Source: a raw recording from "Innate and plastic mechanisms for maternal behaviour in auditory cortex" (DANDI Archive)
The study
Virgin female mice can learn to retrieve isolated pups while co-housed with a mother and litter. The authors imaged calcium in excitatory or inhibitory auditory cortex neurons while playing tones, recorded pup calls and calls morphed in tempo. 'Prototypical' calls have the most common interval between syllables.

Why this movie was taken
It is one of many recordings made to follow call responses across co-housing; it was not chosen for what it shows. Mouse NV43 (C57BL/6), tested for retrieval every 12 hours, was still classed as naive, 24 h before her first retrieval. Prototypical and non-prototypical calls were played (the session name lists j1a, j8a and j3a; j8a is prototypical), but sound times are not stored. One grey panel: in vivo two-photon imaging of a calcium indicator (type not recorded) in excitatory neurons; a cell brightens as calcium rises with firing. The 59.14 s excerpt has 232 frames, about 0.26 s apart, from raw frames 623-856 of 1220. It has a 3-frame running mean (0.8 s), light smoothing, fixed contrast with gamma 0.7, and no motion or bleaching correction, so brightness can also change if tissue shifts in or out of the plane. Scale not recorded; orientation may be rotated or mirrored.

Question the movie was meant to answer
Which excitatory neurons, if any, change calcium during playback of pup calls, and does this differ between call types at this stage?

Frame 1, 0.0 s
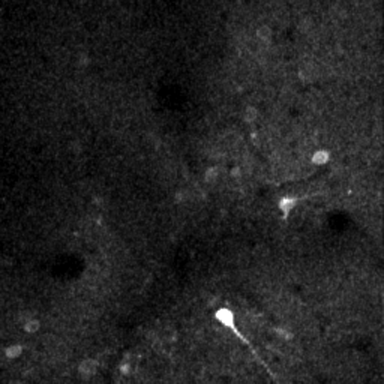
These are excitatory neurons of auditory cortex in a virgin female that has not yet retrieved a pup. Sound reaches them through thalamic and cortical synapses. When they spike, voltage-gated channels admit calcium, which the indicator binds, and the soma brightens within a fraction of a second and fades as calcium is pumped out. Inhibition normally keeps such firing sparse, so a call may recruit only a few cells. The experiment asks which cells those are, and whether prototypical calls recruit them differently from calls with altered syllable timing, before retrieval begins.

At this moment most labelled neurons look quiet: faint rings of indicator-filled cytoplasm surround darker nuclei, set in dim neuropil of fine dendrites and axons. The dark round gaps and the thin curved strip are probably blood vessels. Three neurons stand out: one ring-shaped, one with two short processes, and one saturated soma with a long, slightly beaded process, probably a dendrite. A single frame cannot separate recent firing from heavy indicator expression; the saturated cell's filled soma could reflect either, or poor health, and clipping would hide further rises there. Activity must therefore be judged against each cell's own baseline, and without sound times a rise cannot be assigned to a call.

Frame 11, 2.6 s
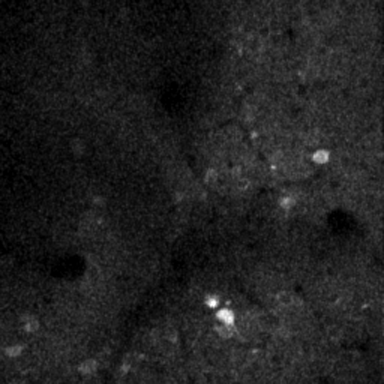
Several excitatory neurons are firing, or recovering from firing, while the cortex stays at nearly the same depth. Small vessel gaps and dim resting rings keep their places and contrast, so these changes belong to individual cells. The saturated and two-process neurons are clearing calcium: the two-process soma loses more than half of its extra brightness in about 2 s, and its processes fade with it. The saturated neuron's dendrite fades first at its far end, probably because a thin distal branch gives little signal and drops out of sight soonest.

New firing begins meanwhile. A small spot beside the saturated soma and several neurite segments farther away brighten together by about 1.3 s and fade together; they are probably branches of one neuron whose soma lies outside the plane. The saturated cell's compact neighbour climbs steeply between 1.5 and 2.3 s, as spike-driven calcium entry would predict, and a faint cell against its other side starts to brighten. The ring-shaped neuron stays bright with little change. Without sound times, no call can be assigned.

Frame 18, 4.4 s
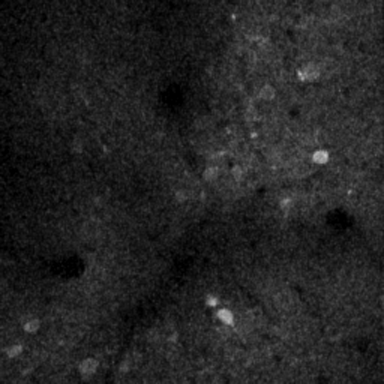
Recent bursts are being cleared in several neurons while new ones start elsewhere. The saturated neuron, its bright neighbour and the two-process neuron all dim with their positions unchanged, as calcium extrusion predicts. The faint cell against the saturated neuron completes a brief transient, peaking near 2.8 s and nearly gone by 3.8 s. That is as quick as some virally expressed indicators report; in other cortex, GCaMP6s fell by half in 1.8 s on average, with a wide spread (PMC4177405).

A soma beyond the bright ring-shaped neuron is the clearest new event. It stays low until about 3.8 s, then brightens by 4.4 s with one edge strongest, so it has probably just fired; the bright edge may be the part of the cell best placed in the plane. Short neurites near the middle flash at about 3.3 s, which could be dendrites or axons carrying spikes. The ring-shaped neuron stays bright, either because its resting signal is high or because it fires steadily. No call can be assigned.

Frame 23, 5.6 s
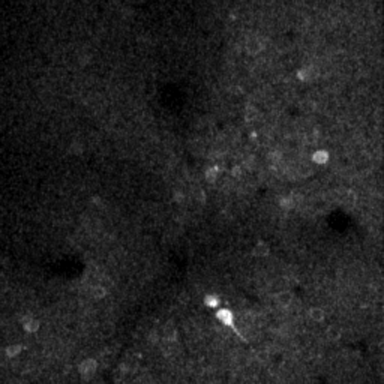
The saturated neuron fires again, and calcium refills its soma and dendrite together. Its soma stops dimming at about 4.6 s and climbs back toward clipping by 5.6 s, while the near part of its dendrite becomes visible from about 4.9 s. Spikes travelling back from the soma open calcium channels in dendrites, which explains why both brighten in step. Its compact neighbour rises over the same second, perhaps through shared input, though two cells rising together could be chance.

The soma beyond the ring-shaped neuron peaks at 4.9 s and has lost about half of its extra brightness by 5.6 s, keeping the same bright edge: a short burst followed by calcium clearance. A compact spot against another soma also peaks near 5.1 s, probably in a neurite. Fainter ring-shaped and angular somata begin to stand out from about 5.4 s in places where dim outlines already existed, so they are probably firing weakly rather than arriving. No call response can be identified.

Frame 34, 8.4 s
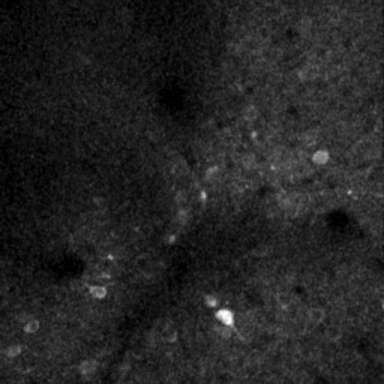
A group of excitatory cells begins to fire close together, led by one beside a vessel. Its soma shows a weak rise near 6 s, returns to a faint ring, then brightens sharply from about 7.9 to 8.4 s with its nucleus still dark, as a burst of spikes filling the cytoplasm with calcium would do. Fine processes and spots around it light in the same second and may be its dendrites. Two small somata nearer the dark curved strip and a small spindle-shaped body start to rise at the same time, so shared excitatory input is plausible.

The saturated neuron stays clipped from 5.4 s with its near dendrite visible, which suggests sustained or repeated firing; clipping hides the detail. The cell against its other side makes its own brief transient, peaking at 6.9 s and falling by about half within a second, while the compact neighbour fades slowly. These neurons follow separate time courses within a few soma widths, which a change of depth would not readily produce. No call can be assigned.

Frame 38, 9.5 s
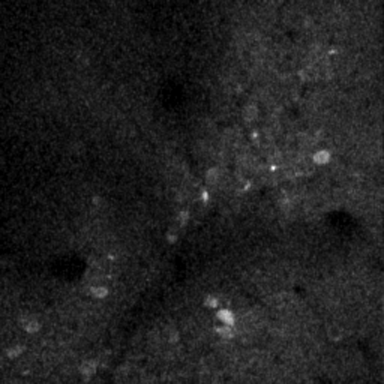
The neuron beside the vessel has completed the rise of a calcium transient and is recovering, which supports firing. Its soma peaks at about 8.7 s and dims through 9.5 s in the same place, while the spots around it fade too. The two small somata near the dark curved strip peak at the same time and decay more slowly. Three cells rising within about half a second suggests a common input, although one such event could be coincidence.

The saturated neuron finally clears calcium: its soma leaves clipping after 8.4 s and its dendrite fades ahead of the soma. The cell against its other side begins another small rise by 9.5 s. A compact spot, probably a dendrite or axon cut crosswise, brightens from about 8.4 s and peaks near 9.2 s, as a local spike-driven rise in a small compartment would. The spindle-shaped body dips and then brightens again, so it may be firing repeatedly. Each structure keeps its own timing while dim rings and vessel gaps stay fixed. No call can be assigned.

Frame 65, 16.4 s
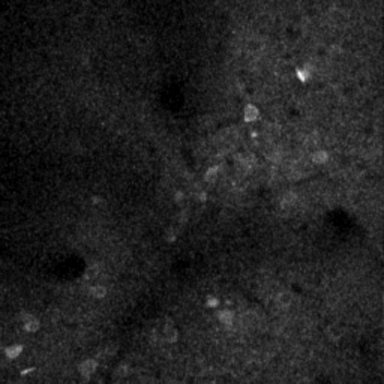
The neuron with the neurite spot beside it fires a burst at the end of this interval. Its soma stays a faint ring in one place until about 15.9 s, then its cytoplasm brightens around a dark nucleus by 16.4 s, while the neurite spot hardly changes. A soma farther away with one bright edge, which had a transient near 4.9 s, rises in two steps from 14.8 s, so it probably fires more than once.

Other cells repeat earlier patterns. The neuron beside the vessel and the two small somata near the curved strip rise together again at about 15.1 s, as they did near 8.7 s, which strengthens the case for shared input. The small spot by the saturated soma and the distant neurite segments also flash together again near 13.6 s, as branches of one neuron would. The compact neurite spot peaks once more at 12.0 s. After brief rises near 12 s, the saturated and ring-shaped neurons dim by 16 s, probably as their firing falls and calcium is cleared. No call can be assigned.

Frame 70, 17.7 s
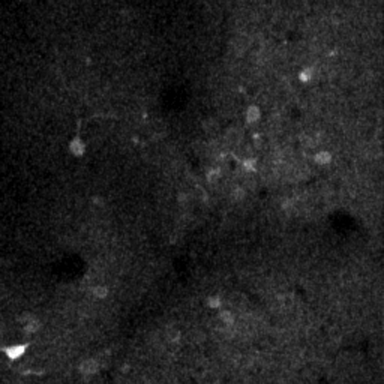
Four excitatory neurons start calcium transients in quick succession as the neuron beside the neurite spot recovers. That neuron peaks at 16.9 s and loses about half of its extra brightness by 17.7 s, a short burst followed by clearance. A star-shaped soma and its process brighten together from about 16.4 s and peak near 17.1 s. A pear-shaped neuron then rises from 16.9 s, and its process shows over a longer, bent course by 17.7 s; neurites do not grow that fast, so calcium entry has probably made an existing process visible.

The pyramidal-looking neuron at the field's edge holds steady until 16.9 s, then climbs to clipping by 17.7 s as short processes appear on either side, as spikes filling soma and dendrites would do. A neurite next to it had already flashed and may belong to another cell. The tissue makes one brief sideways jolt near 17.6 s, only about a tenth of a soma width, far too small to replace these cells. The near coincidence suggests shared input, but no call can be identified.

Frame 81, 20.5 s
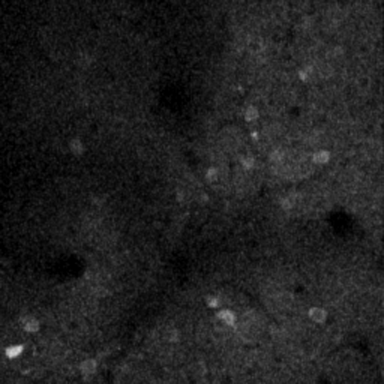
Most of the neurons that fired together around 17 s are now clearing calcium, while a new one fires at the end. The pear-shaped neuron and the star-shaped soma lose about half of their extra brightness in roughly 2 s, and their thin processes vanish before their somata, as small compartments would. The soma with one bright edge and the neuron beside the neurite spot also fade in place.

The pyramidal-looking neuron stays clipped until about 19.4 s and then declines, which suggests more spikes than a single brief burst, although clipping hides the peak.

A ring-shaped soma farther from the saturated neuron gives the new event. It is close to its resting level until about 19.7 s, then stands out by 20.5 s as bright cytoplasm around a dark nucleus, while vessel gaps and neighbouring rings stay fixed, so spike-driven calcium entry is the best reading. The saturated neuron, a dim ring by now, begins a slower rise. That ring shows a nucleus without much indicator, so its filled look when bright was largely clipping. No call can be assigned.

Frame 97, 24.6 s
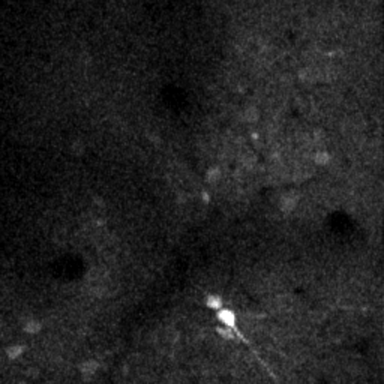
The saturated neuron fires strongly again at the end of this interval. Its soma rises modestly to about 22 s, dips, then climbs to clipping by 24.6 s as its long beaded dendrite lights along its length, as expected when spikes spread back from soma to dendrite. Its compact neighbour and the cell against its other side brighten in the same second. Nearby neurons receiving common input could do this, but dim rings and vessel gaps show no matching change; the tissue jolts sideways only slightly.

Earlier, the small spot by that soma and the distant neurite segments flash together for a third time near 22.0 s. An isolated spot along the dendrite's path lights with them and probably belongs to the same branches, not to the saturated cell. This repetition is strong evidence for one neuron firing outside the plane.

The ring-shaped neuron that rose at 20.5 s fades with a half-time of about 2 s and rebounds slightly near 24.3 s, a plausible calcium decay with a little more firing. The pyramidal-looking neuron keeps fading as calcium is cleared. No call response can be identified.

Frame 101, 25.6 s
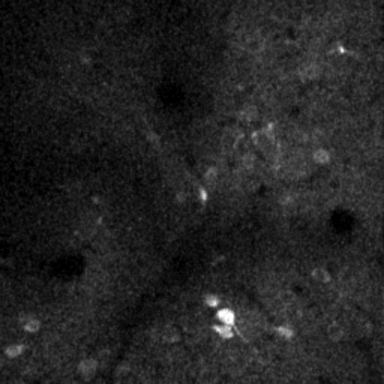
This is the busiest second so far, with several neurons and neurites raising calcium almost together. The cell against the saturated neuron's other side peaks near 25.2 s. A soma beyond the saturated dendrite rises from barely visible to bright by 25.6 s, and a more distant ring-shaped soma starts to rise around its dark nucleus. Curved neurites near the middle, a distant neurite with short branches and the compact, elongated body near the middle all brighten too. Fine vessel gaps and resting rings stay in place, so this is best read as shared excitatory drive, either from sound or from spontaneous network activity.

The saturated neuron stays clipped, so continued firing would be hidden, but the far part of its dendrite fades, as expected if the strongest firing is over and thin branches lose their signal first. Its compact neighbour passes its peak and dims. The saturated soma shows a slightly dimmer interior, probably its nucleus, which counts against indicator filling the whole cell. No call can be assigned.

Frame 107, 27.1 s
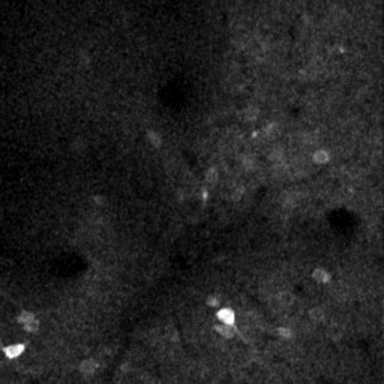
The pyramidal-looking neuron at the field's edge fires again. Its soma is near its recent low until about 25.8 s, then climbs to clipping by 27.1 s as short processes show on either side, the same pattern as near 17.7 s. Spikes filling soma and dendrites with calcium explain this, and frame averaging would stretch an even faster onset. One of two somata nearby brightens in the same second, so the two may share input.

The other active cells move through separate phases. The distant ring-shaped soma peaks near 26.6 s around its dark nucleus, and a second ring nearby rises with it. The spindle-shaped body peaks near 26.1 s. The curved neurites break into spots and fade within about a second, as small compartments clear calcium. The saturated neuron remains clipped, and its dendrite brightens again by 26.4 s, which points to renewed spikes, while both cells against it dim. The soma beyond its dendrite passes its peak and fades. No call can be assigned.

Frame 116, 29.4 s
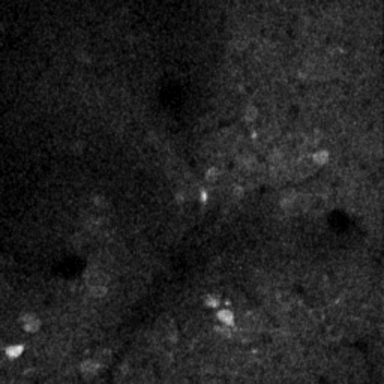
After a burst of shared activity, most of the recently active neurons are clearing calcium. The saturated neuron's dendrite is lost by about 27.9 s and its soma leaves clipping and dims steadily. The distant ring-shaped soma falls by half in about 1.3 s and is near rest by 29 s. The cell against the saturated neuron fades more slowly. The pyramidal-looking neuron also dims and loses its short processes before its soma; thin branches losing signal first fits recovery from a burst.

Two structures behave differently. The compact, elongated body near the middle, perhaps a neurite or a soma edge, rises a second time by 27.9 s and stays bright, which suggests continued firing. The small spot beside the saturated soma brightens again at about 29.4 s with a faint rise in the distant neurite segments that accompanied it before, so the neuron supplying these branches probably fired weakly. Resting rings and vessel gaps keep their places throughout. No call can be assigned.

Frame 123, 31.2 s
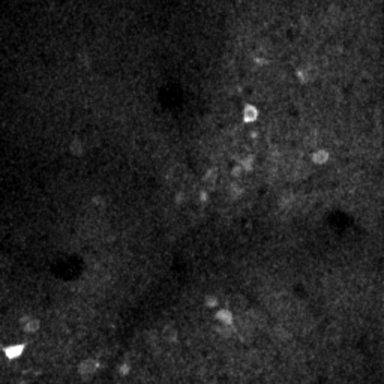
The excitatory neuron beside the small neurite spot fires again and gives the clearest onset so far. Its soma remains a faint ring through 30.7 s, then its cytoplasm brightens by 31.0 s and more by 31.2 s around a nucleus that stays dark. The neurite spot and the oval soma farther away barely change, as expected if spikes admit calcium into particular cells. It is the same cell that rose near 16.4 s, and the soma with one bright edge rises with it as it did then; a third structure farther out, a short neurite or soma edge, joins them. Repeated pairing suggests shared input, though two events are few.

Shortly before this, the star-shaped soma rises by 30.2 s and a soma at the field's margin makes a brief transient near 30.7 s. The pyramidal-looking neuron returns to clipping from about 30.2 s with its processes visible again, so it probably bursts repeatedly. The saturated neuron continues to clear calcium, and the small spot beside it fades. No call can be assigned.

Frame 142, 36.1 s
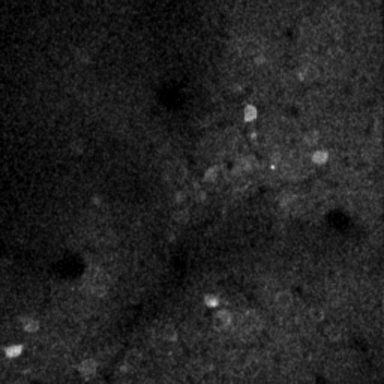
The neuron beside the neurite spot completes a strong burst and then fires again before recovering. Its soma is clipped from about 31.5 to 33.0 s, with a thin process at one corner, falls until about 34.3 s, rises slightly to 35.0 s and falls again by 36.1 s. That second small rise explains part of its slow recovery: more spikes added calcium while the first load was being extruded. Its outline stays fixed, and the neurite spot and oval soma are nearly constant. The soma with one bright edge and a short neurite farther out peak with it near 31.7 s and decay faster, which supports shared input for the onset.

Other neurons follow separate courses. The compact neurite spot makes a new transient near 34.8 s, and the saturated cell's compact neighbour rises by about 35.3 s. The saturated neuron itself has cleared most of its calcium and is now a faint ring with a dark nucleus, as a healthy resting cell should look. A distant ring-shaped cell brightens by 36.1 s, and the pyramidal-looking neuron recovers, losing its processes first. No call can be assigned.

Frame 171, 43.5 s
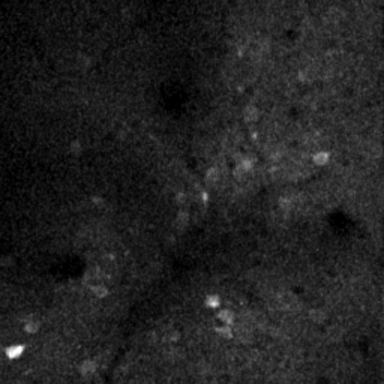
The neuron beside the neurite spot finishes clearing calcium, fading in place to a faint ring by about 42 s, with no new rise to interrupt it. Its whole recovery took about ten seconds, partly because the cell had fired a second time near 35 s.

Other neurons fire meanwhile. The saturated neuron has a clear transient near 38 s, with its beaded dendrite lighting alongside the soma, and its compact neighbour rises in the same second. The pyramidal-looking neuron also climbs from about 37.1 s to clipping by 37.8 s and stays high for several seconds, which suggests sustained firing. Three cells rising together point to common input, but could be chance. A neurite spot and the soma it touches peak together at 37.1 s, so they may be one cell.

The star-shaped soma rises again by about 41.7 s. The cup-shaped soma by the vessel is the cell that fired near 8.7 s; it makes two smaller transients, near 40.7 and 43.2 s. The cell against the saturated neuron and the elongated body near the middle start new rises at 43.5 s. No call can be assigned.

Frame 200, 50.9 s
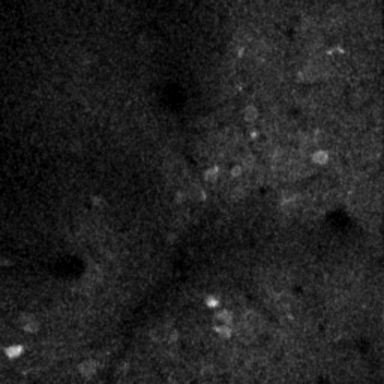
Several neurons fire on separate schedules, and one fires repeatedly. The saturated neuron's compact neighbour peaks near 45.5 and 48.6 s with a trough at about 47 s, so it probably bursts every few seconds. The saturated soma itself stays a faint ring. The cell against its other side has its own transients, near 44.0, 47.3 and 50.6 s; its peak at 47.3 s falls in the neighbour's trough, so these two cells do not rise and fall together. The oval soma is dim near 46 s and partly recovers by 48 s, probably from a change in its own firing; a very slight jolt of the tissue near 47 s is too small to explain it.

Brief calcium rises appear in neurites and small cells: the compact spot and a small soma near the curved strip peak together at 48.3 s, and a spot against another soma peaks at 49.6 s. A distant neurite spot also rises by 49.9 s, and as it fades a thin bent continuation remains. The elongated body near the middle decays after 44 s. The pyramidal-looking neuron declines from about 46 s with a small rebound near 49.9 s. No call can be assigned.

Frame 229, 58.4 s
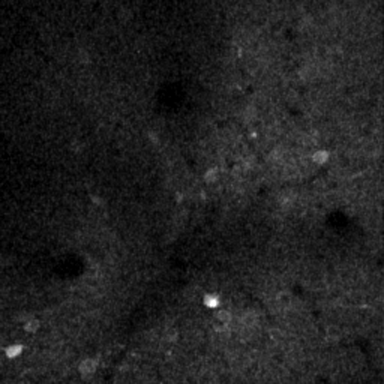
A group of excitatory neurons fires almost together early in this interval. The star-shaped soma with its straight process, the distant pear-shaped neuron with its thin dendrite, and the pyramidal-looking neuron all rise from about 51.1 s and peak near 52 s, and the saturated cell's compact neighbour peaks about half a second earlier. The oval soma and neurite spot change little. The star-shaped and pear-shaped neurons also rose within a second of each other near 17 s, so common input is plausible. Their processes fade before or with their somata, as calcium clearance predicts.

A small soma near the dark curved strip then gives a clean transient. It rises from about 52.4 s, peaks near 54.0 s, loses half of its extra brightness in about 1.5 s and is nearly at rest by 57.1 s. The same cell made smaller rises near 8.7, 15.1 and 48.3 s. A short neurite far from it peaks near 54.2 s, and the spindle-shaped body near 56.8 s.

The saturated cell's compact neighbour keeps firing in bouts, with peaks near 55.2 s and again from 58.0 s, while the saturated soma stays dim. No call can be assigned.

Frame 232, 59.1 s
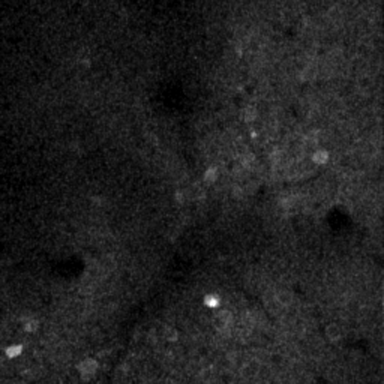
No neuron shows a clear new burst in this last interval; the field is mostly quiet apart from one cell. The saturated neuron's compact neighbour, which began a new rise near 58 s, stays clipped, so it is probably still firing. The saturated neuron beside it is at its dimmest, a faint ring that blurs into the noise, which is what a resting cell with little calcium would look like. The pyramidal-looking neuron continues its slow decline, and the neuron beside the neurite spot is at most a faint ring. The oval soma dims slightly, while the neurite spot barely changes.

Across the excerpt, many excitatory neurons and neurites raised and cleared calcium at fixed places, some of them repeatedly. The steepest and most complete transients were in the neuron beside the neurite spot near 31-32 s and the small soma near 54 s, but they were far from the only ones. Without sound times, none can be called a pup-call response, and call types cannot be compared.

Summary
Excitatory auditory cortex neurons fired sparsely and on individual schedules throughout this excerpt. In awake auditory cortex, fewer than 5% of neurons typically fire strongly at any instant (PMC2214813). Here at least fifteen somata, and several neurites, brightened quickly and faded over one to a few seconds, as spikes admit calcium and pumps remove it. Resting rings and small vessel gaps kept their places and contrast, so depth shifts cannot explain most changes. Sideways jolts were about a tenth of a soma width at most; a slight slow drift in depth remains possible.

Dendrites appeared when their somata filled with calcium: the saturated neuron's beaded process was bright at 0.0 s, absent at 9.5 s and bright again at 24.6 s, when its soma clipped again. The neuron beside the neurite spot fired near 16.9 s and strongly at 31-32 s, with a smaller rise at 35 s, and rested by about 42 s. The pyramidal-looking neuron had repeated long elevations after 17 s. The saturated cell's compact neighbour fired in bouts and was clipped at the end.

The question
The movie answers the first part only as far as activity: many excitatory neurons changed calcium during the recording. Clear examples are the neuron beside the neurite spot, the small soma peaking near 54 s, the star-shaped and pear-shaped neurons near 17 and 52 s, and the group near 24-27 s. Onsets coincided slightly more often than shuffled timing predicts, which fits common input but does not identify it.

None can be called a pup-call response, because sound times are missing and spontaneous firing looks the same. Call types cannot be compared. Quiet cells need not be unresponsive: in visual cortex, under 10% of isolated single spikes were detectable in this kind of imaging (PMC8060029). One excerpt from one naive mouse cannot show a stage effect, although in other work call responses in virgin auditory cortex grew during co-housing before retrieval began (PMC8387235).

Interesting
1. A small spot beside the saturated soma and several distant neurite segments lit together near 1.3, 13.6 and 22.0 s, and did so in a companion recording of the same plane. They are probably branches of one neuron outside the plane. Confidence: high that they are co-active, moderate that they are one cell. Test: a structural z-stack, or filling that single cell.

2. The neuron beside the vessel and two small somata near the curved strip rose together near 8.7 and 15.1 s. Common input, possibly a sound, could do this; but in the companion recording the first did not follow the other two. Confidence: low. Test: many repeats with sound times.

3. The saturated soma looked filled when bright but became a ring with a dark nucleus by 36.1 s. Clipping at high calcium explains this better than poor health or nuclear indicator. Confidence: moderate. Test: imaging below saturation, with a static red marker.

